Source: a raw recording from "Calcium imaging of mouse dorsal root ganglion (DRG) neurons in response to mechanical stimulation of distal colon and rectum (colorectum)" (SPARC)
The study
The authors remove the colorectum with its spinal nerves and T12 to S1 DRGs, keep them in 32–34°C Krebs solution, stimulate the colorectum mechanically and then chemically, and image whole ganglia to find which neurons respond and where they lie.

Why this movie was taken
It is one of many recordings in a survey across ganglia, animals and stimuli, not picked for its content. It shows the T13 DRG of mouse 20191129 (male, 8.8 weeks, saline group), live and still connected to the colorectum. VGLUT2 sensory neurons express GCaMP6f (brighter when calcium rises); few of a ganglion's neurons serve the colon. The stimulus, read from the file name, is mucosal shear (fluid flow along the lining; 20–30 ml/min in the record); onset times are not recorded. Top: widefield fluorescence, reduced in size. Bottom: same field, aligned, rise over baseline relative to surroundings (black none, white 5%), lightly smoothed; it hides field-wide changes, and movement, focus shifts or debris can light it up. 175 frames, 0–34.8 s, about 0.2 s apart, one in 20 kept, so brief events can be missed. The record's frame rate does not fit this file; scale unknown.

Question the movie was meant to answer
Does calcium change in any neurons of this ganglion during mucosal shear, and if so where and when?

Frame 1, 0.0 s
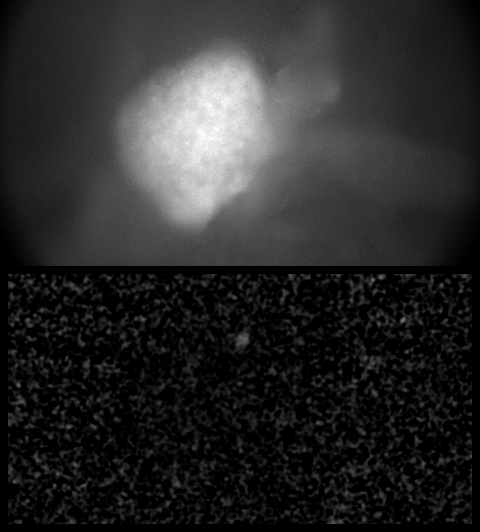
This T13 ganglion holds the cell bodies of sensory neurons whose peripheral axons run out to the body, a few of them to the colorectum, and whose central axons enter the spinal cord. Normally, flow along the mucosa would deform endings in the gut wall and open mechanically gated channels. The resulting spikes travel up the axon and, on invading the soma, open voltage-gated calcium channels; GCaMP6f then brightens and fades over roughly a second, outlasting the spikes. The experiment asks which somata, if any, report shear this way. T13 supplies the colon through the splanchnic pathway, so only a sparse response would be expected.

The ganglion appears intact and glows throughout, with a mottled texture from many crowded, overlapping VGLUT2 neurons at resting calcium; pale strands beside it are probably nerve or root. That glow reflects reporter expression and resting fluorescence, not firing. Nearly all the ganglion is indistinguishable from noise in the change map. The exception is one faint, roughly soma-sized patch inside the ganglion, near its margin on the side facing the attached tissue, a percent or two above baseline. One neuron may already hold slightly raised calcium, through ongoing firing or an earlier response, but a local focus shift could look similar. With shear onset unknown, I cannot attribute it to the stimulus.

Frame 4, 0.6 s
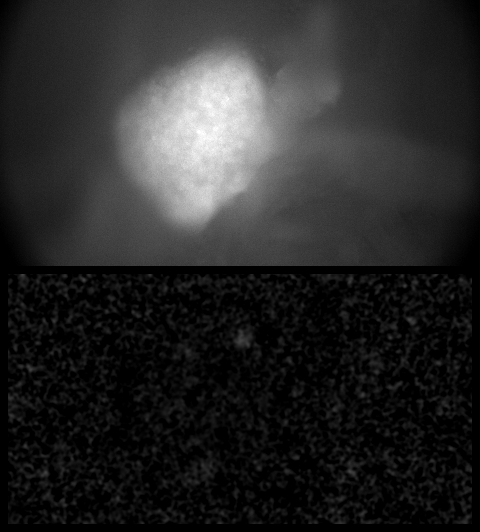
The one candidate neuron near the ganglion's margin is already losing signal, and no other soma joins it. The patch stays soma-sized and fixed in place, but falls from about 1.7% to 1.1% over baseline within 0.6 s. That is the course expected of a soma clearing calcium after spikes that ended before or near the start of the recording, since GCaMP6f fades over roughly this time once firing stops. The ganglion barely shifts sideways in this interval, so lateral movement is a poor explanation, although a small relaxing focus change is not excluded.

Fainter, more diffuse patches inside the ganglion and toward its narrow end barely exceed the background and lack a stable cell-like outline. They more likely come from scattered light or slight focus differences than from firing neurons in this plane. Without a visible onset in any cell, nothing here yet marks a response to shear.

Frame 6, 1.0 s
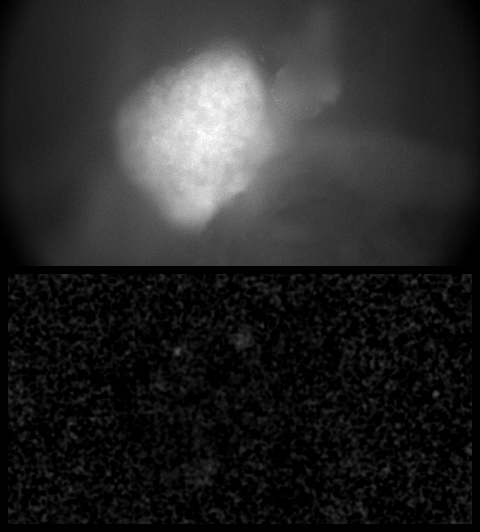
A small neuron inside the ganglion begins to take up calcium at 1.0 s, the first onset in this recording. A compact point appears there about 3% above its starting level, well beyond the flicker at that place. GCaMP6f rises within about a tenth of a second of a spike, so one or a few spikes could have arrived since the previous moment. Its small size suggests a small soma, or one in sharp focus. A similar-looking point well outside the ganglion, where no somata are expected, lies within the noise there.

The marginal candidate keeps clearing calcium. Its soma-sized signal has fallen to roughly half its starting level with no new rise, which suits pumps and exchangers removing calcium after earlier firing better than a fresh volley of spikes; relaxing focus could still contribute. The diffuse patch toward the narrow end has held its position and could be blurred light from deeper neurons. One onset in one cell, with flow timing unrecorded, does not yet show a response to shear.

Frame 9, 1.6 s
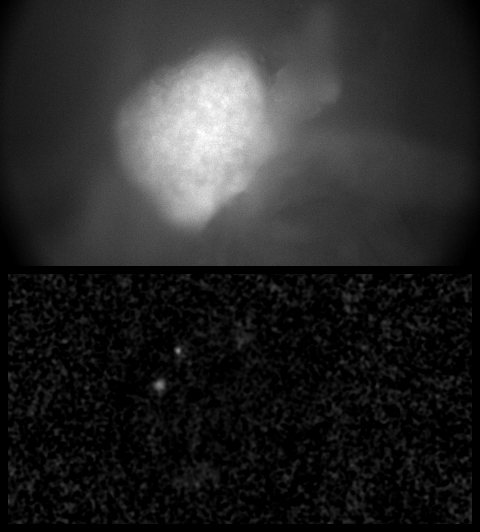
A second, larger neuron in the interior of the ganglion is now taking up calcium, joining the smaller cell that rose at 1.0 s. Its compact signal emerges between 1.0 and 1.2 s and strengthens at 1.4 and 1.6 s without moving. Because GCaMP6f rises within about a tenth of a second of a single spike, this climb suggests several spikes adding calcium faster than the soma clears it, though smoothing could stretch the rise. The increase is only about 3%, probably because haze from overlapping neurons dilutes it.

The smaller cell has stayed in place and strengthened, to a similar few percent, so it is an active soma rather than a passing particle. It may look smaller because it is a smaller cell or lies in better focus. Meanwhile the marginal candidate keeps fading, against a shared focus shift. Two nearly coincident onsets could reflect common drive from shear, but spontaneous firing remains possible, and the ganglion shows none of the jolting that flow might cause.

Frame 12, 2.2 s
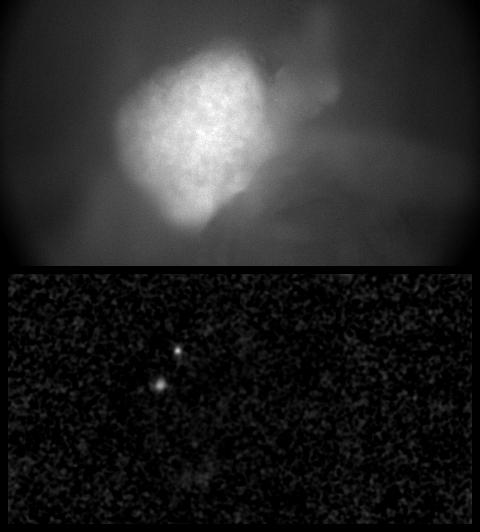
Both active neurons are still gaining calcium or holding it high, so spikes are probably still reaching their somata. The larger cell brightens slightly between 1.6 and 2.2 s, and the smaller one more clearly. Neither has started to fade about a second after it appeared. A single spike or brief burst should be past its peak by now, so repeated firing is the better explanation, although slow calcium clearance in the soma could add to it.

The tissue between the two cells stays at baseline, so there is no sign of calcium spreading from one to the other. DRG somata also have essentially no synapses between them. Each is probably driven along its own axon, perhaps by a shared stimulus, but the link to shear remains unproven.

The marginal candidate has sunk into the background by 2.2 s, consistent with completed calcium clearance or a focus shift that has reversed. The diffuse patch at the narrow end is also weaker, and no further neuron joins.

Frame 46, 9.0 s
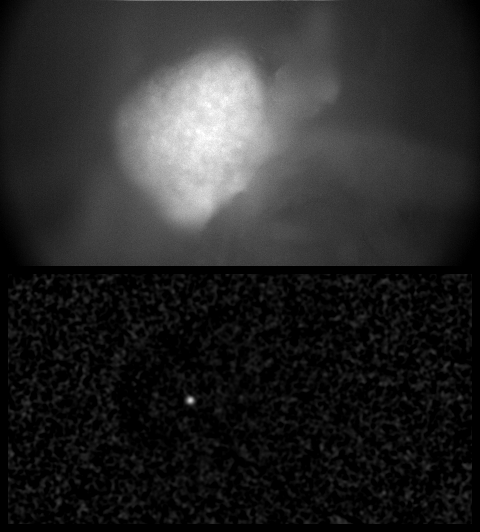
The two early neurons finish their bouts and a third starts. The smaller cell climbs to its peak at 2.8 s, about 8% above baseline, then loses most of that within a second and is near rest by about 4.2 s, as expected when spikes stop and pumps and exchangers clear calcium. The larger cell peaks near 2.2 s and sinks much more slowly, taking about three seconds to halve and reaching the background near 8 s. Tapering firing, or slower clearance in a bigger soma, would explain its tail.

From 4.8 s the ganglion is jerked sideways in brief pulses, 0.6 to 1 s apart at first and each under 1% of its width; the crescents at its margin come from this movement. Another shear recording of this ganglion begins pulsing at the same time, whereas its two distension recordings do not, so the pulses probably mark the flow starting. If so, both early neurons fired more than three seconds before it.

A different soma near the ganglion's centre switches on between 8.2 and 8.4 s and is brighter by 9.0 s, after a brief sag, so further spikes are adding calcium. It starts about 3.5 s into the pulsing. A late-reached ending, or independent spontaneous firing, would fit.

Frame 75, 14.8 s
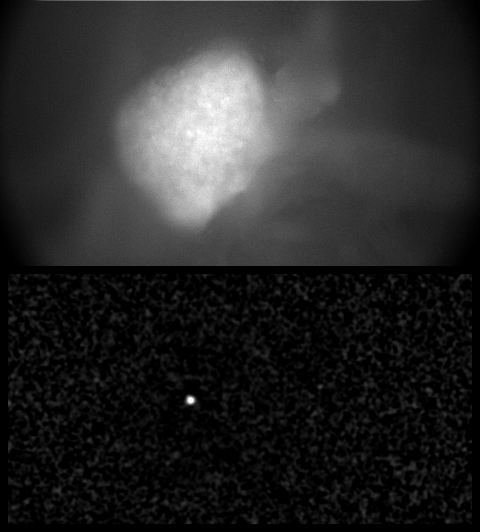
The central neuron is now firing strongly in separate volleys, while every other soma stays at rest. Its calcium climbs to about 10% above baseline by 10.0 s, beyond the map's 5% ceiling but clear in the raw fluorescence. It sags briefly near 10.6 s, recovers, then falls to about a third of its peak at 11.6 s before building again to a maximum near 13.4 s.

From 13.4 s the signal declines for over a second to a similar low at 14.6 s, then more than doubles by 14.8 s. Slow falls and abrupt rises fit pauses in spiking, with pumps and exchangers clearing calcium, followed by new volleys. In this kind of preparation, GCaMP6f separated single spikes up to about 4 Hz [PMC6513768], so a sag lasting most of a second means that few or no spikes arrived. A focus shift should have disturbed neighbouring cells as well.

The deep pauses lie about 3 s apart and do not follow the more frequent jerks of the ganglion, so simple pulse-by-pulse pacing by flow looks unlikely; slow changes at the ending or intrinsic bursting remain. Gut-wall contractions are a weaker candidate if the bath contained nifedipine, as in the group's earlier work [PMC6513768].

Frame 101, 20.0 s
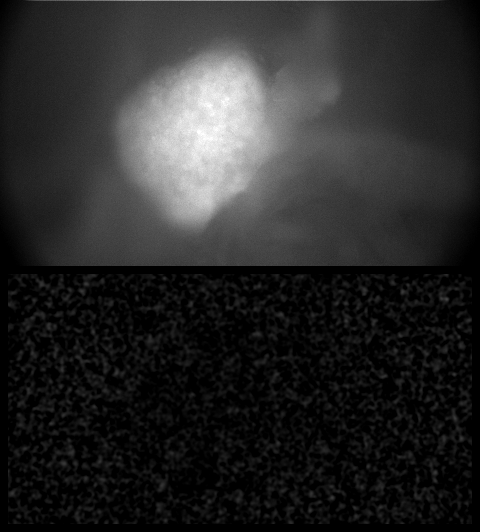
The central neuron delivers its last volley and then clears its calcium. After the jump at 14.8 s its signal dips once more near 15.2–15.4 s and returns to about 10% at 15.6 s. From there it falls smoothly, halving in under a second, to about 1.5% by 17.6 s and a trace thereafter; firing has therefore largely stopped soon after 15.6 s, and pumps and exchangers bring the soma back to rest. The recovery argues against a damaged cell overloading with calcium, which would be expected to stay bright.

A weaker soma toward the narrow end of the ganglion rises meanwhile, peaking at about 2% near 15.8 s and fading by about 18.5 s. It is faint, but a neuron fires at the same place in two other recordings of this ganglion, so it is probably a fourth active cell, perhaps lying out of focus.

The ganglion is then quiet by 20.0 s. It is still jerked at 16.2 and 18.8 s, so if these jerks come from the flow, the flow did not stop when the central cell fell silent. Its ending may have adapted to continuing flow, or a spontaneous burst may simply have ended.

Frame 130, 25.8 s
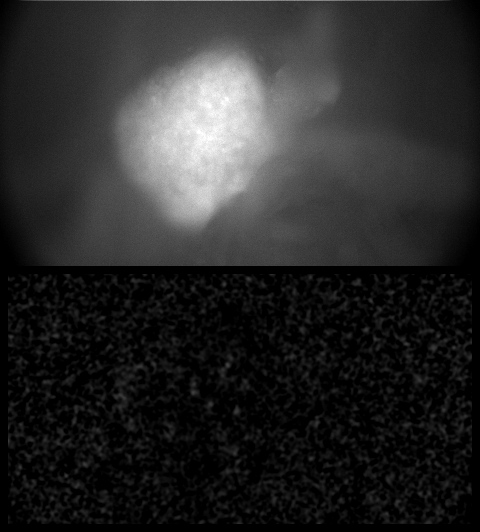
No neuron fires strongly in this interval, and the three clear responders stay near resting calcium. Several faint spots inside the ganglion build slowly from about 20 s, reaching roughly 1% by 23–25 s, together with a pale crescent along the margin away from the nerve. A margin has no reason to gain calcium in step with separate somata, so a gradual change in position or focus across the mottled, crowded cells explains the crescent and perhaps the spots.

The spots are not fully explained that way. Two of them also brighten, after about 20 s and at the same places, in another shear recording of this ganglion, but not in its distension recordings. Flow may push the tissue along the same path each time; alternatively these cells may fire weakly and late during flow. Their slow, shared rise, without separate abrupt onsets, favours tissue displacement, and I cannot exclude weak firing.

The ganglion is still jerked about every 2.5 s, so flow probably continues. The central neuron's bout is not repeated, which fits an adapted ending or a finished spontaneous burst.

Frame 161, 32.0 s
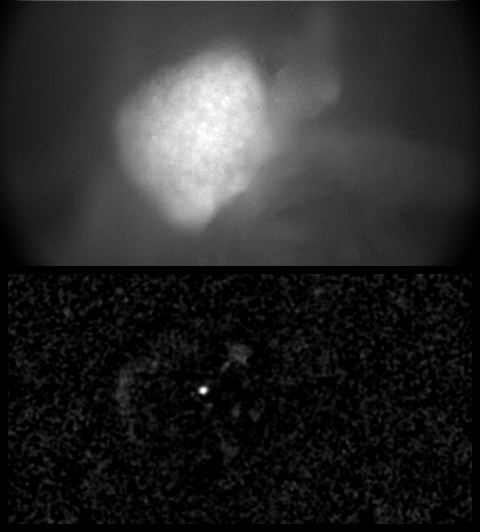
Another neuron near the ganglion's centre now fires strongly. It is a close neighbour of the cell active from 8.4 s, two to three soma-signal widths away, and that earlier cell stays at rest. Its calcium shows a small, brief rise near 27.8–28.0 s, probably one or a few spikes, then takes off at 28.6 s and climbs steadily to about 8% by 29.8 s. It holds there until about 31 s and eases to about 7% by 31.8–32.0 s. Such a sustained plateau needs spikes arriving faster than the soma can clear calcium between them; the slight easing suggests slower firing.

The marginal crescent is clearer and fluctuates, and an angular patch strengthens near the margin facing the attached tissue. The ganglion has shifted, with a small lasting step just after 31.4 s, but the patch lies where a soma fires in another recording of this ganglion, so an out-of-focus neuron is also possible. The new cell's compact, stationary signal does not follow these changes.

The regular jerks run through this onset and were under way long before it. If they mark flow, this ending responded after more than 20 s, or the bout is spontaneous.

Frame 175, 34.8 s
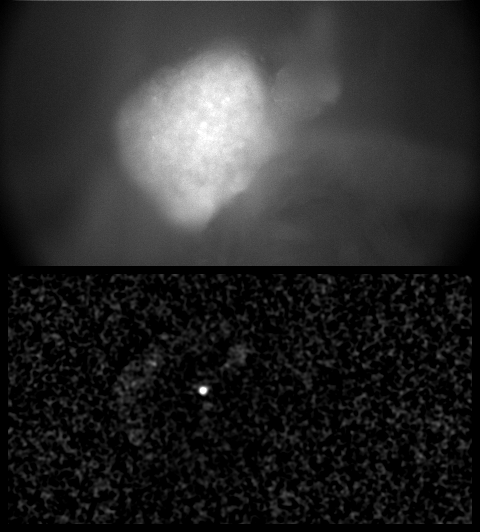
The central neuron that switched on at 28.6 s keeps its calcium high to the end of the recording, so spikes are still reaching its soma. Its signal sags from about 7% to 6.5% near 33.6 s and climbs back to about 8% by 34.8 s, when the cell also stands out in the raw fluorescence. Firing therefore eased and then quickened again. The bout has lasted about six seconds, and its recovery lies beyond the movie.

No other soma convincingly joins. The marginal crescent persists. The patch toward the attached tissue grows to about 2% near 33 s; movement or an out-of-focus neuron could produce it.

The regular jerks ended at 31.4 s, after which the ganglion rests in a slightly different position. If they marked flow, this neuron goes on firing, and even strengthens, for over three seconds after flow stopped, which a simple shear response would not do; an after-discharge or a spontaneous bout would. The ganglion thus shows two early responders, one strong bout near its centre and one late bout in a neighbouring cell, besides a faint fourth cell in mid-recording. None of them repeats, so shear remains unproven as their cause.

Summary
Sensory neurons of this T13 ganglion fired in separate bouts while nearly all their neighbours stayed at rest. In such cells, spikes arriving from peripheral endings open voltage-gated calcium channels in the soma, GCaMP6f brightens, and pumps and exchangers then clear the calcium. Two interior cells rose from 1.0–1.2 s: the smaller peaked at 2.8 s (about 8%) and was near rest by 4.2 s, while the larger (about 4%) faded slowly until about 8 s. A third fired strongly from 8.4 s, paused deeply at 11.6 and 14.6 s and recovered from 15.6 s. A faint fourth, toward the narrow end, rose near 15.8 s. A fifth, a close neighbour of the third, fired from 28.6 s to the end. From 4.8 to 31.4 s the whole ganglion was jerked in brief pulses that probably mark the flow.

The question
Yes, calcium rises in four neurons clearly and in one weakly, at the places and times above; their compact, stationary signals separate them from movement. The early marginal candidate was probably another neuron finishing a bout, because a soma fires at that spot in two other recordings of this ganglion.

Shear is not shown to be the cause. The pulses begin at the same time in another shear recording of this ganglion and not in its distension recordings, and in an L6 shear recording several neurons rise just as movement starts. Taken as the flow period, the pulses put two responders over three seconds before flow, one 3.5 s after it began, and one more than 20 s in and outlasting it. The first three also fire in the distension recordings, at other times. Purely mucosal endings would be a surprise in this number, since they make up about 1% of mouse splanchnic colonic afferents [PMC6288476]. Nothing here identifies these cells as colonic, and true flow times are unrecorded. Faint spots that build after 20 s, two of them also in the other shear recording, may be displacement or weak late responses.

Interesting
1. The third neuron paused deeply twice, about 3 s apart, without following the jerks. Under distension the same cell fired two bursts about 2 s apart. Intrinsic bursting, or slow changes at the ending, fits better than pump pacing. The group's earlier bath already held nifedipine [PMC6513768], which makes contractions less likely. I am confident of the pauses, not of a rhythm. Record flow and gut pressure with the ganglion, and vary pump speed.

2. Neurons took turns, the two strongest being close neighbours 20 s apart. Coupling through satellite glia is unlikely: in 3-month-old mice none of 148 dye-filled DRG neurons was coupled to other cells [PMC9916822]. Separate endings or chance suffices. Repeat timed flow to see whether the order recurs, and map each ending with local probing.

3. Flow probably pulls on the nerves as well as the mucosa. Mesenteric endings, about half of mechanosensitive splanchnic colonic afferents, fire when the mesentery is stretched [PMC6288476], so a "shear" response here could be a traction response. This is a guess. Compare flow with gentle traction alone, and with the mesentery firmly pinned.

